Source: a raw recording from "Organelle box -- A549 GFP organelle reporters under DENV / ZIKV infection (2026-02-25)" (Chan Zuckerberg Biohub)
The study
Live A549 human lung adenocarcinoma cells, each well carrying one GFP-tagged organelle marker, were imaged in 3D every 6 h on a spinning-disk confocal in two uninfected wells, a dengue-infected well and a Zika-infected well.

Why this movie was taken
It is one of 9 dengue fields (well C3) for the NCLN marker, in a collection that also has 8 Zika and 17 uninfected fields, made to follow organelles over time with and without virus. It was not chosen for what it shows and may be uneventful. Left panel: GFP-tagged NCLN, an endoplasmic reticulum marker, as a maximum projection that may not span the whole cell depth, reduced in size, gamma 0.7; the brightest parts can saturate. Right panel: label-free phase of the same field, one plane. Nothing reports which cells are infected. Four frames, at 0, 6, 12 and 18 h after the first; filming began a few hours after virus was added, dose not given. 0.352 µm per pixel. Cells can move, divide or detach unseen between frames. Contrast is fixed; bleaching, drift and focus are not corrected. Fields of one well may overlap and are not independent replicates.

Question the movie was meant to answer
In a well given dengue virus, do the NCLN-GFP signal, cell shape or cell number change over 18 h, and if so when and in which cells?

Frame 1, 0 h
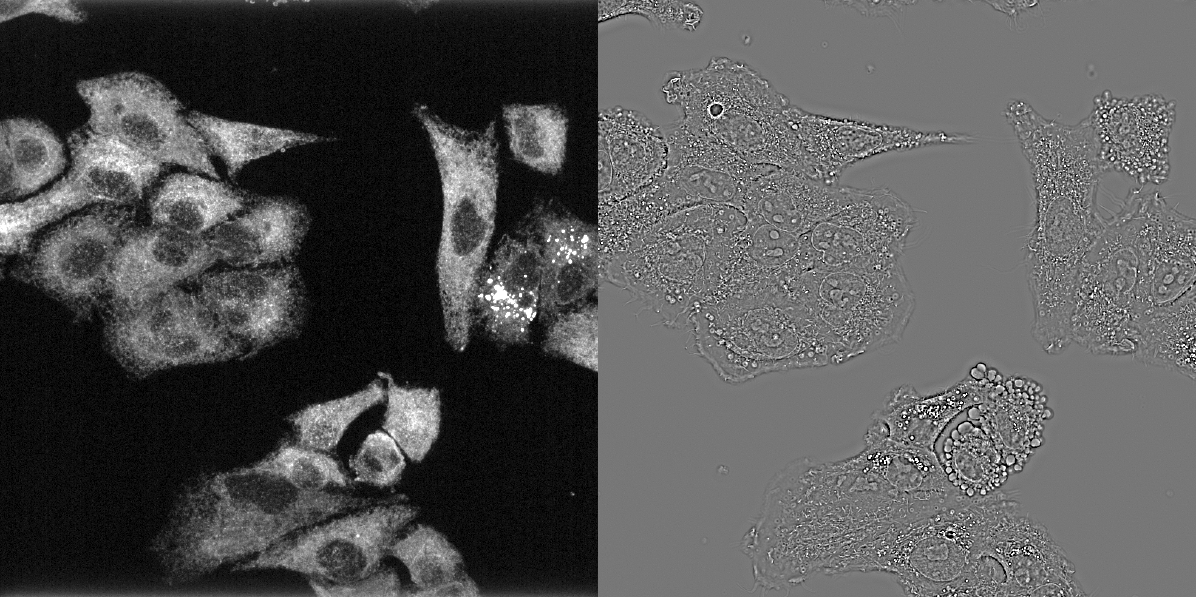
These A549 cells are spread in loose epithelial islands with open space around them, and their ER looks largely ordinary at the start of filming. NCLN (nicalin) is an ER membrane protein; in other work it associates with NOMO and TMEM147 behind the Sec61 channel, helping multi-spanning proteins insert into the membrane. Dengue depends on this same organelle: its polyprotein is threaded through the ER membrane, its RNA replicates in invaginated ER pockets, and new virions bud into the lumen. The experiment asks whether that occupation visibly alters the ER, or the cells' shape or survival.

In most cells NCLN-GFP fills the cytoplasm as a fine meshwork, densest around the nucleus, thinning toward the spread edges and excluded from the nuclear interior. Two neighbouring cells differ, carrying clusters of very bright puncta over a dim ER; these could be tagged protein in aggregates or lysosomes, or autofluorescent granules. In phase, a few compact cells, in the lower island and beside the elongated cell, are covered in rounded blebs, suggesting stress, early death or incomplete spreading. A few hours after virus addition, neither feature identifies infection, since both can occur in uninfected cultures.

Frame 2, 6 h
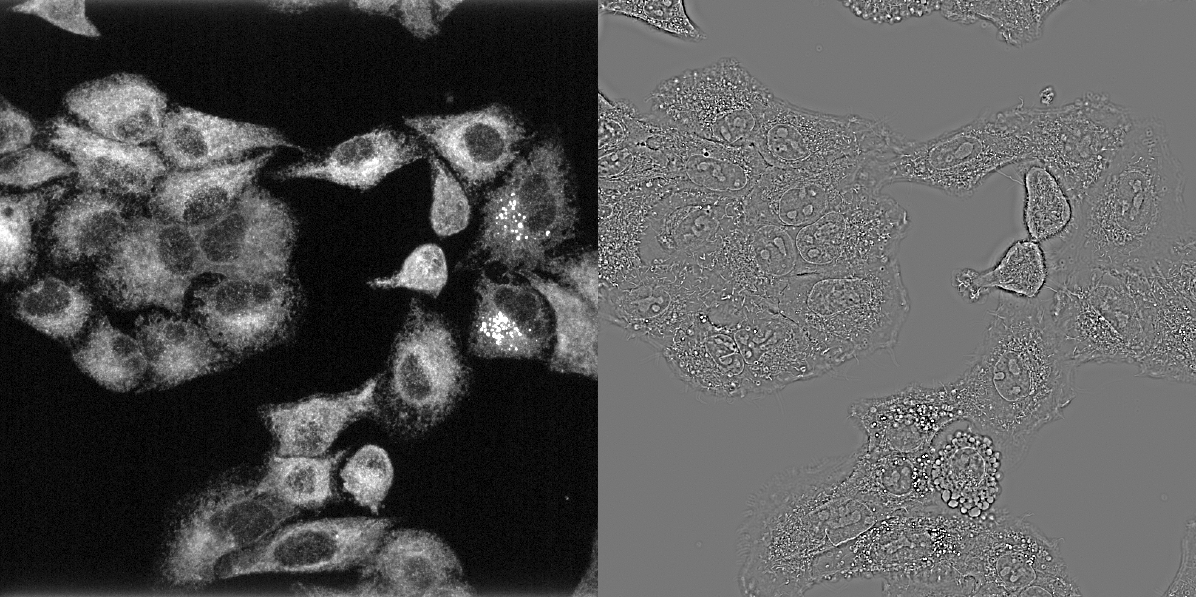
The cells are still migrating, spreading and probably dividing, with no shared change in their ER that would point to dengue. The left island now touches the cells across the gap through a newly stretched cell at its upper end, and it has gained cells, by division or by arrivals. The elongated cell is no longer recognisable. Near its former place, two small, smooth-edged cells touch in phase and hold compact, bright NCLN-GFP. They are probably daughters of a recent division, though retracting cells would look similar; their brightness may only mean that the ER is packed into a thicker body. In the left island, one cell with a single large nucleus already has its ER denser on one side, but most cells keep it more even.

The two punctate cells have moved apart but kept their bright granules beside the nucleus. They remain spread and attached, so the granules do not signal rapid death. Fewer cells bleb: one heavily blebbed cell remains in the lower island. Well-spread cells with ordinary ER meshwork now lie near two of the earlier blebbing sites, including the one by the former elongated cell. If these are the same cells, that blebbing was reversible, which favours incomplete spreading over early death.

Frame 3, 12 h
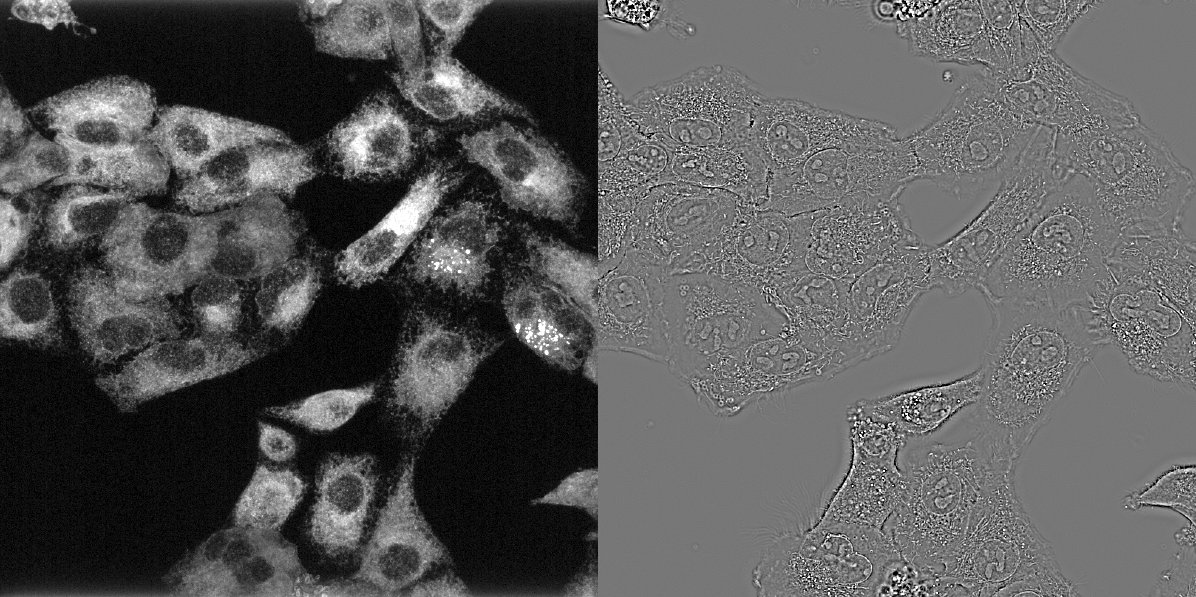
The ER in several cells has become lopsided, with NCLN-GFP concentrated in a dense patch against one side of the nucleus. It is clearest in the elongated cell that forms a second bridge across the gap, in neighbours above it and in a few left-island cells; at 6 h most ER was more even, and compact patches now cover about 1.3% of the cell area, up from 0.7%. In other work, flaviviruses gather ER into perinuclear replication compartments, which in Zika-infected HeLa cells rise from about 16 h after infection and form with dengue too (PMC10754076). The timing could therefore fit early dengue remodelling. Migrating or recently divided cells can also stack ER beside the nucleus, where a projection looks brighter, and many neighbours keep an ordinary meshwork, so infection remains unproven.

Two adjacent left-island cells, each with a patch, lie where one large-nucleated cell with one-sided ER lay at 6 h, so they are probably its daughters. The two compact cells are gone as such; the bridging cell may be one that respread, fitting division better than death. The punctate cells stay spread and keep their granules. Well-spread cells occupy the heavily blebbed cell's former area, but its fate is unclear. Compact, granular cells at the field's edges look stressed or dying, though there is no general cell loss.

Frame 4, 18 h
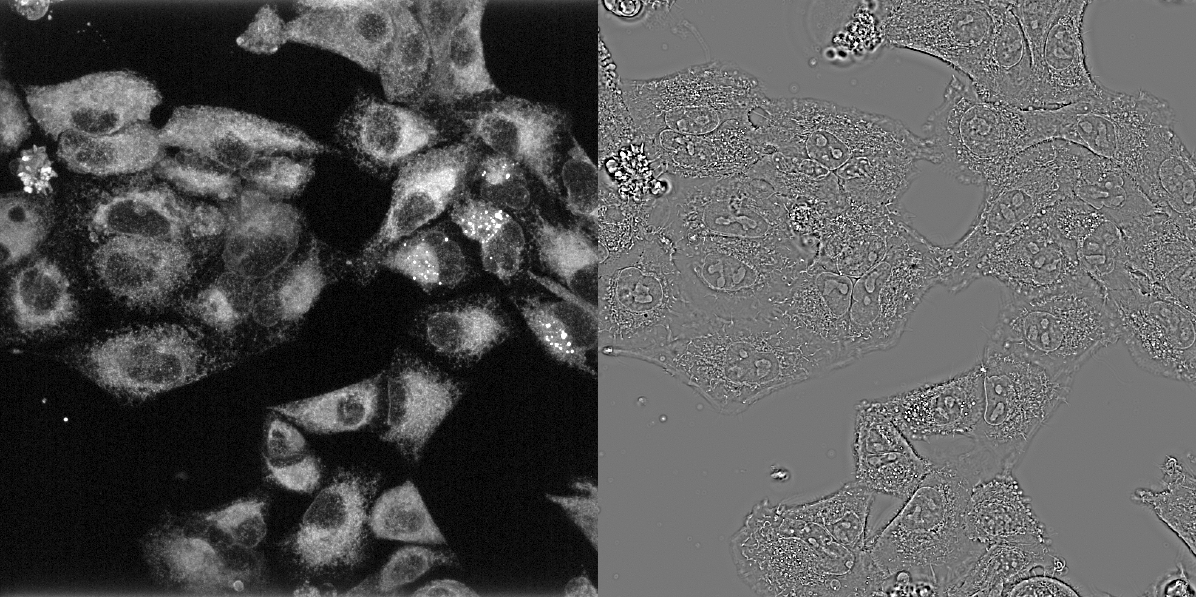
The population is still growing, while dense one-sided ER has spread to more cells without becoming general. Where two cells carried bright granules, four neighbouring cells now do. Both probably divided and shared their granules, since the four together hold about 40, much as the two did earlier; no mitosis was captured, and new granules or arrivals are possible. Continued division would argue that the granules are tolerated rather than toxic.

Lopsided ER is now more common among the cells right of the gap: granule-bearing cells, and a cell where an evenly filled one lay at 12 h, hold dense NCLN-GFP beside the nucleus. The bridging cell and the paired left-island cells keep their patches. In the neighbour above the bridging cell, the patch appears to have switched sides of the nucleus, if it is the same cell. That does not decide the cause, because viral ER clusters also move and merge in other work (PMC10754076). Patches this compact are scarce in the three uninfected fields compared, where one-sided ER is broader and milder, so a dengue effect is plausible though still untested in any one cell. Many left-island cells keep an even meshwork.

Granular, blebbed bodies at the left and upper island edges are probably dying cells, and a smaller one lies within the left island. Occasional blebbed or rounded cells also occur without virus, so these isolated losses cannot be assigned to dengue.

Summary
A549 cells spread and migrate as loose epithelial islands, their ER forming a meshwork that is densest around the nucleus. NCLN belongs to ER machinery that, in other work, helps insert multi-spanning membrane proteins (PMC9630114); dengue uses the same membranes to make its polyprotein, replicate its RNA and assemble virions. At 0 h most cells had ordinary meshwork, two neighbours carried bright NCLN-GFP-channel granules, and a few compact cells blebbed. By 6 h the islands touched across the gap, two small touching cells (probably daughters) had appeared, and only one heavily blebbed cell remained in the lower island. At 12 h several cells held dense ER on one side of the nucleus, including two probable sisters in the left island, and a second cell bridged the gap. By 18 h this lopsidedness was more common among the cells right of the gap, four cells carried granules, and the field held more cells than at the start, despite isolated dying cells. Division and migration contributed, but the compact patches were scarce in the uninfected fields compared, so virus-driven remodelling is plausible though unproven.

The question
Partly answered. NCLN-GFP distribution changes in some cells: compact one-sided patches cover about 0.3, 0.7, 1.3 and 1.3% of the cell area at 0, 6, 12 and 18 h, mainly in the bridging cell and its neighbours, with a few in the left island. Two other fields of the dengue well rise from at most 0.2% to about 1%, whereas three fields from the two uninfected wells end at or below 0.14%. Mean NCLN-GFP signal in cell areas falls about 11% by 18 h; two uninfected fields fall 10 and 16%, so this is not a dengue effect. Shapes change throughout without a shared rounding response. Cell number rises from about 27 to about 40 by hand count, edge cells included, although arrivals count too. Cell-covered area rises 22%, all before 12 h, against 38 to 72% over 18 h in the uninfected fields; the other dengue fields also stop expanding after 12 h. A few cells look dying at 12 and 18 h. This favours a dengue effect on ER and spreading, but infected cells are unmarked, there is only one dengue well, and its fields are not independent, so a well difference is not excluded.

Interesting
1. Granule-bearing cells go from two to four neighbours between 12 and 18 h, while the granule number stays near 30 to 45. Daughters may inherit long-lived aggregates or lysosomes; moderately likely, since no division was caught. Minute-scale imaging, LAMP1 staining and an untagged control for autofluorescence would test inheritance and identity.

2. Two left-island cells, probably sisters, hold dense ER patches at 12 and 18 h where one cell with one-sided ER lay at 6 h; by 18 h their nuclei abut and the patches lie away from the shared border. Division geometry or an inherited viral compartment could explain this. A patch above the bridging cell seems instead to switch sides of the nucleus, which either cause would allow. Low confidence, as cell identities are uncertain. Staining for dsRNA, NS3 and a centrosome marker, compared with uninfected wells, would separate these.

3. Heavily blebbed cells largely disappear from the lower island by 12 h, and one beside the elongated cell by 6 h, with well-spread cells in their place. Blebbing may be reversible, from incomplete spreading; low to moderate confidence, because detachment is possible. Frequent imaging with a caspase reporter would decide.

